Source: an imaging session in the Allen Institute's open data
# The picture that VIP cells treat almost as a blank screen

A mouse runs on a wheel while a familiar photograph flashes in front of it, over and over. In its visual cortex, the inhibitory neurons that make vasoactive intestinal peptide (VIP) are nearly quiet, although running normally excites them. Then the photograph is swapped for another, equally familiar one. The mouse keeps the same pace, but within a few seconds the VIP cells are almost as active as they would be with nothing on the screen. They stay raised, with wide swings, until the picture changes again.

In this session, eight well-learned pictures held the same VIP population at standing levels that differed fourfold. Visual suppression was strongest near the brain surface, where it could all but cancel the effect of running. The deepest cells were less suppressed and recovered sooner after each flash.

## The circuit and the experiment

Other work has established the outline of this circuit. VIP cells inhibit somatostatin cells, which inhibit pyramidal cells, so VIP activity tends to lift a brake on the local network. Somatostatin cells inhibit VIP cells in return. Running activates VIP cells (Dipoppa et al., 2018, Neuron). High-contrast gratings suppress them while driving somatostatin cells (Millman et al., 2020, eLife). In the task used here, familiar images suppress VIP cells, which ramp up between flashes and climb further when a flash is left out (Garrett et al., 2020, eLife).

This session followed 53 VIP cells in one head-fixed, six-month-old male mouse, using the calcium indicator GCaMP6f at about 11 frames per second. Forty-six lay in primary visual cortex (V1): 21 at 75 µm below the surface, 17 at 150 µm and 8 at 225 µm. Seven lay at 292 µm in the neighbouring lateral area, LM. Activity is given as percentage fluorescence above a cell's resting level (ΔF/F), and differences as points on that scale.

For an hour, a picture appeared for 250 ms every 750 ms, and the mouse earned water by licking when it changed. It had met these pictures in 49 earlier sessions. There were 100 changes and 135 omitted flashes. Five minutes of blank grey screen came before and after the task, and a 30-second film, shown ten times, closed the session. The mouse ran for 43% of the task, mostly late. Its pupil widened when it ran, so effects of running here include those of arousal.

The mouse was impulsive. In the first 45 minutes it cut short 988 of 1,027 trials by licking early. Overall it licked at 54 of 95 test changes, but also at 7 of 15 sham changes, so little can be learned here about perceptual decisions. Its impatience had one benefit. Early licks postpone the change, so a single picture could repeat for as long as 205 seconds, giving the circuit time to settle. Each run of one picture is called a block below, and pictures go by their numbers in the Allen set.

## 1. Each picture sets a standing level of activity

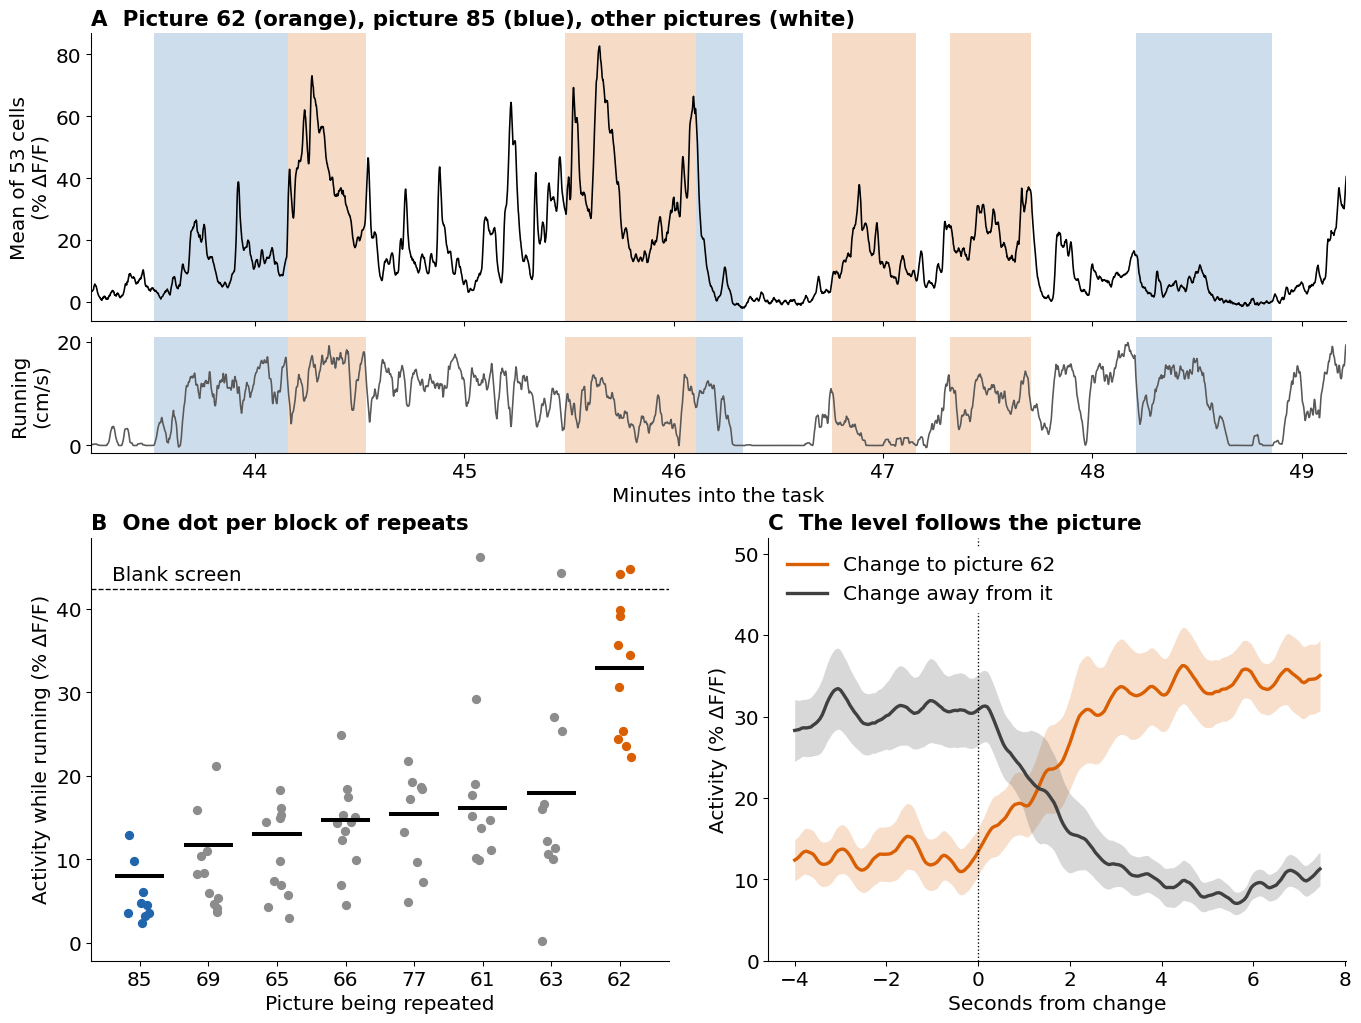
While the mouse ran, the population averaged 8% under picture 85, between 12% and 18% under six other pictures, and 33% under picture 62 (panel B, where bars average all flashes). Running in front of the blank screen gave 42% after the task (dashed line) and 34% before it, at less than half the speed. Seven pictures therefore suppressed the population strongly, and one only mildly. Picture 62 gave the highest activity of the eight in 35 of the 53 cells, and picture 85 the lowest in about half.

The level followed the picture in both directions (panel C). A change to picture 62 raised activity from 13% to 34%, with a rise on 11 of 12 occasions. A change away lowered it from 31% to 9%, with a fall on all 12. Both shifts were half complete in about 1.5 seconds, or two flashes, a figure that includes the indicator's own lag. Activity sagged somewhat in long blocks but was still about 25% after a dozen seconds.

Behaviour does not explain this. The mouse ran at 10.7 cm/s under picture 62 and 9.1 cm/s under picture 85, and its pupil diameter differed by 3%. Picture 62 happened to appear only in the second half of the task, but within the last 17 minutes the contrast was still 33% against 7%. In that period three other pictures reached about 20%, so picture 62 tops a graded series. After allowing for running, pupil, licking and time, 42 cells differed between pictures more than shuffled blocks would allow. Fluorescence in the surrounding tissue differed by about 2 points between the two extreme pictures, against 25 points in the cells.

Picture 62 seems to spare most cells more than it excites them. The cells that gained most from it were those that gained most from a blank screen (rank correlation 0.82). A likely mechanism is that each picture recruits somatostatin cells to a different degree, and picture 62 recruits few at this spot in the visual map. My guess is that it has little contrast there. Neither the pictures' content nor the somatostatin cells could be examined.

## 2. The pattern across cells identifies the picture

The pictures did more than turn one dial. During running, the activity of the 53 cells over a single flash cycle identified which of the eight was showing about 55% of the time, in blocks withheld from fitting. Chance is 12.5%. Accuracy held at 54% without picture 62, and at 57% with the overall level removed. The overall level alone gave 23%. Running, pupil, gaze, licking, brain movement and time together gave 16%. When the mouse stood still and the cells were quiet, accuracy fell to 28%. The faint glow around the cells, presumably VIP branches, also identified the picture (45%), but the cells kept most of their accuracy once it was discounted.

For the median cell, behaviour and elapsed time predicted 9% of the variation from flash to flash. Adding the picture raised that to 23%. So VIP cells, often treated as reporters of arousal, here carried a good deal of information about the scene. Each probably samples a somewhat different set of tuned excitatory and inhibitory neighbours.

This need not be a memory of the picture. Late in an omission, fluorescence still identified the missing picture about 40% of the time. But estimates of fresh firing, which discount lingering calcium, gave only 15%, against 30% for ordinary flashes. Though noisy, they fit the report that VIP omission responses do not specify the omitted image (Najafi et al., 2025, iScience).

## 3. Near the surface, vision overrides running

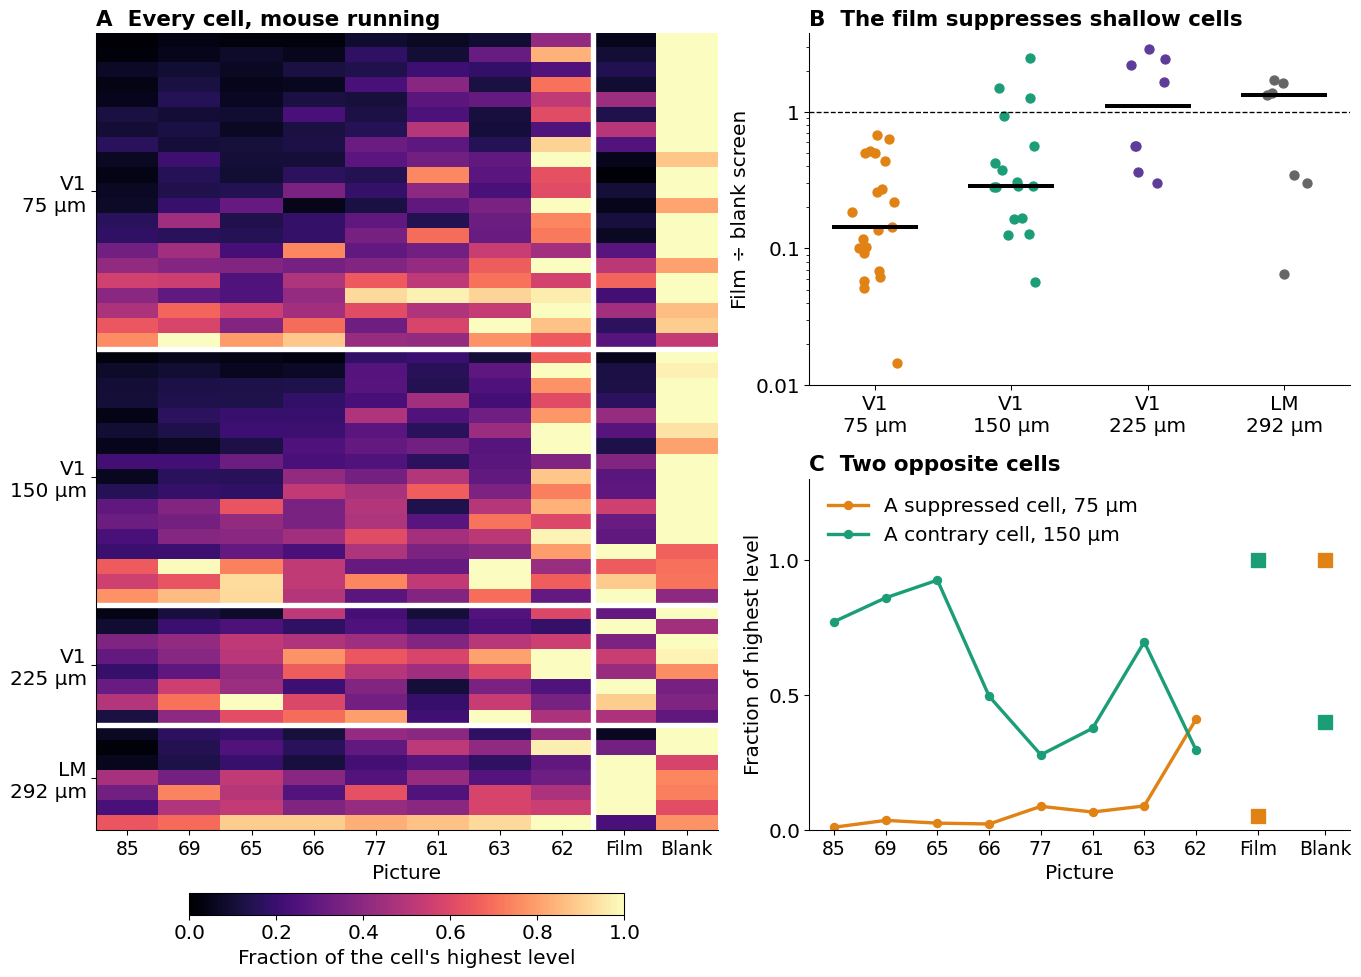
Suppression was weakest in the deep cells. Under the seven suppressive pictures, the median V1 cell kept 22% of its blank-screen activity at 75 µm, 27% at 150 µm and 59% at 225 µm, all during running. The upper two depths did not differ reliably, and the overall trend was modest (rank correlation with depth 0.3). The film, a different stimulus shown outside the task, produced a clearer gradient: 14%, 29% and 111% (panel B; rank correlation 0.54). This gradient survived allowance for cell brightness and position, and it held against either blank period. The deep LM cells resembled the deep V1 cells, though area and depth cannot be separated for them.

The film drove the population more on its first showing (30%) than on the next three (4–13%), when the mouse was still running. Without that first showing, the three depths kept 4%, 16% and 70%, so even deep cells were somewhat suppressed.

Running therefore meant different things at different depths. At 75 µm it added 28 points of activity on the blank screen, 4 under the suppressive pictures and 1 during the film. At 150 µm it added 46, 16 and 19 points, and at 225 µm 20, 15 and 22. The shallowest cells thus receive a strong running-related drive, but express it mainly when the scene lets them. The deeper cells express it in all three conditions, though at 150 µm vision more than halves it.

Shallow VIP cells may receive more visually driven inhibition, or deeper ones more visual excitation to offset it. They may also be different molecular subtypes. The evidence is limited: only eight V1 cells lay at 225 µm, and the main blank-screen and film values each rest on about a minute and a half of running.

## 4. Deep cells recover first

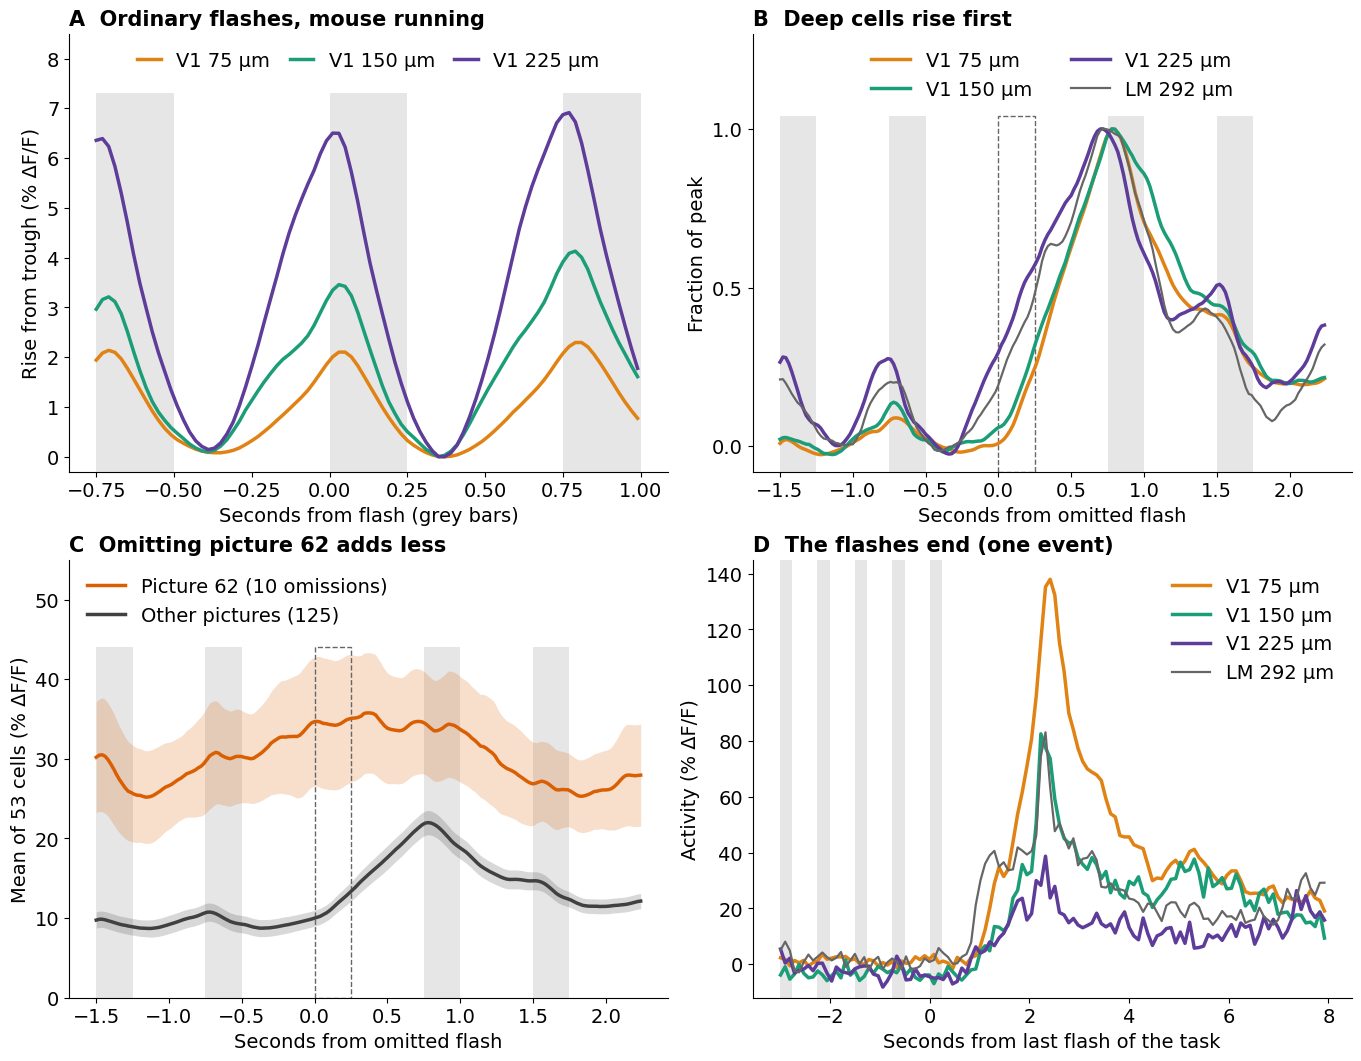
The familiar ramp between flashes was present. Forty-three cells were locked to the flash rhythm, and 38 of them peaked within 130 ms of picture onset, having climbed through the preceding gap. During running, the swing was about 6 points at 225 µm and 2 points at 75 µm (panel A). Omissions raised activity in 46 cells. The population rose by 12 points when the mouse ran and 6 when it stood still, and the rise was intact on omissions without licking.

The deep cells went first (panel B). Cells at 225 µm began climbing before the missing flash was due, and reached half their peak 0.16 seconds after that moment. Cells at 150 and 75 µm followed together, at 0.40 and 0.42 seconds. The deepest V1 cells led the shallowest by 0.26 seconds (95% interval across omissions, 0.14 to 0.36). Scan timing cannot produce this, since the 150 and 225 µm planes were imaged simultaneously. The size of the rise was similar at all three depths, 10 to 13 points, in line with the lack of significant depth differences that Najafi and colleagues found across the Allen dataset. The LM cells were also early (0.26 seconds) but rose by only 4 points.

The order of single cells within the ordinary flash cycle repeated between separate halves of the data (correlation 0.76). The ramping cells most suppressed by the film peaked latest (rank correlation 0.67).

One mechanism could link depth and timing. Suppose each flash leaves behind suppression that fades over hundreds of milliseconds. Lightly suppressed deep cells would escape within the normal half-second gap. Heavily suppressed shallow cells would mostly need the longer gap that an omission provides. They would then look like detectors of the missing flash without having to predict anything, though this session cannot exclude prediction. Electrical recordings in this task found that visual cortical firing ramps smoothly through the time of an omission (Nitzan and Buzsáki, 2025, Science Advances).

## 5. Omissions look partly like release from suppression

If an omission frees VIP cells from suppression, omitting a picture that hardly suppresses them should do little. The data lean that way (panel C). Ten omissions of picture 62 raised activity by 1 ± 3 points (mean and standard error), against 10 ± 1 points for the other 125. A ceiling is unlikely, because 19 omissions of other pictures that began from similarly high activity still added about 15 points.

This result is tentative. It compares each omission with the 0.3 seconds before it. Against the preceding 1.5 seconds, the contrast shrinks to 5 versus 11 points and is no longer statistically reliable. Nor did stronger suppression bring a larger rise among the other seven pictures: omitting picture 85 added only 8 points, against 9 to 15 for the rest.

One event also hints at more than simple release. When the task ended and the flashes stopped, the 75 µm cells climbed from near zero to 136%, peaking 2.4 seconds after the last flash (panel D). This exceeded anything they did during the task, although the mouse was neither running nor licking. They then fell back to about 30%. The burst reached every plane, including about 80% at 150 µm and in LM, and the pupil widened by about 15% just afterwards. The overshoot could be a rebound after an hour of inhibition, a specific response to the broken rhythm, or a jolt of arousal. It happened once, so these cannot be told apart.

## 6. A few cells run against the crowd

The most extreme follower of the majority rule was a cell at 75 µm. It sat at 1% under picture 85, 49% under picture 62 and 119% on the blank screen.

A cell at 150 µm was nearly its mirror image (second figure, panel C). It reached 28% under picture 85 and 37% during the film, but only 11% under picture 62 and 15% on the blank screen. Its preference for picture 85 over 62 held in both halves of the data. It was also the only cell that omissions lowered significantly, relative to ordinary flashes. It peaked at about the time the flash was due and then declined, whether or not the flash came. That would fit delayed excitation from the previous picture. In all, 11 cells were more active during the film than on the blank screen, though only five were after its first showing. None of the 21 shallowest cells was among the 11, compared with 8 of the 15 deepest.

Three other cells at 150 µm ran in opposite phase to the ramp, peaking 230 to 340 ms after picture onset even without licking, as if excited by the flash. Two swung most under picture 62, by 11 and 20 points, so that picture is not a blank to every cell. Yet under the other seven pictures the three kept only 17% to 42% of their blank-screen activity. Another cell at that depth gave an extra 17 points of activity to changes that the mouse ignored, where licking and reward cannot be the cause. These exceptions suggest that some VIP cells receive visual excitation alongside the suppression, and that in a few it wins.

## 7. The cells share fluctuations across depths and areas

With the effects of picture, running and pupil removed, V1 cells still rose and fell together. The average pair correlated at 0.26, against zero for time-shifted traces, and 97% of pairs were positive. One common fluctuation carried 28% of the remaining variance. It reached into LM, whose cells correlated with V1 cells at 0.17.

Distance mattered little. Pairs less than 100 µm apart along the cortical surface correlated at 0.30 and pairs more than 250 µm apart at 0.25, a marginal trend. Picture preference was a clearer guide. Among the 43 cells clearly active on the blank screen, pairs with closely matching preferences correlated there at 0.25 once running and pupil were removed, against 0.11 for pairs with opposed preferences. The partnerships thus persisted with no picture present. They were not single cells seen twice: the nearest pairs in different planes were offset by at least 15 µm and shared little frame-to-frame noise.

The probable arrangement is a broad common input, perhaps neuromodulatory, laid over loose groups that share local inputs. Unmeasured face or body movements could contribute to the common part.

## 8. Reward added no visible population signal

Reward activates VIP cells across much of the cortex during initial learning (Szadai et al., 2022, eLife). In this long-trained mouse, 59 rewards changed population activity by −1.5 ± 1.5 points over the following 2.5 seconds, although the pupil widened by 8%. Slowing to drink does not explain the absence, since 26 rewards that found the mouse already still gave 0.0 ± 0.6 points. A reward signal may fade with training, or the continuing flashes may suppress it.

Single cells did appear to respond to licking, but this was mostly mechanical. The start of a lick bout moved the brain by about 4 µm for a third of a second. In step with that movement, 20 cells brightened and 12 dimmed, typically by 3 points. Of the 13 cells that changed after reward, 12 moved in the same direction as their lick artefact. They should not be counted as reward cells.

## What this suggests about the circuit

In this one mouse, running raised VIP activity, and the picture on the screen determined how much of that rise appeared and in which cells. The shallowest cells were the most tightly controlled by vision and among the last to escape it.

If these cells inhibit somatostatin cells as they do elsewhere, running should lift the brake on pyramidal cells most where the scene provides little drive. That would extend to natural pictures the proposal by Millman and colleagues that VIP cells boost responses to weak stimuli. It remains a hypothesis here, and it makes a testable prediction: somatostatin cells in the same patch of cortex should rank the eight pictures in roughly the opposite order, responding strongly to picture 85 and least to picture 62.

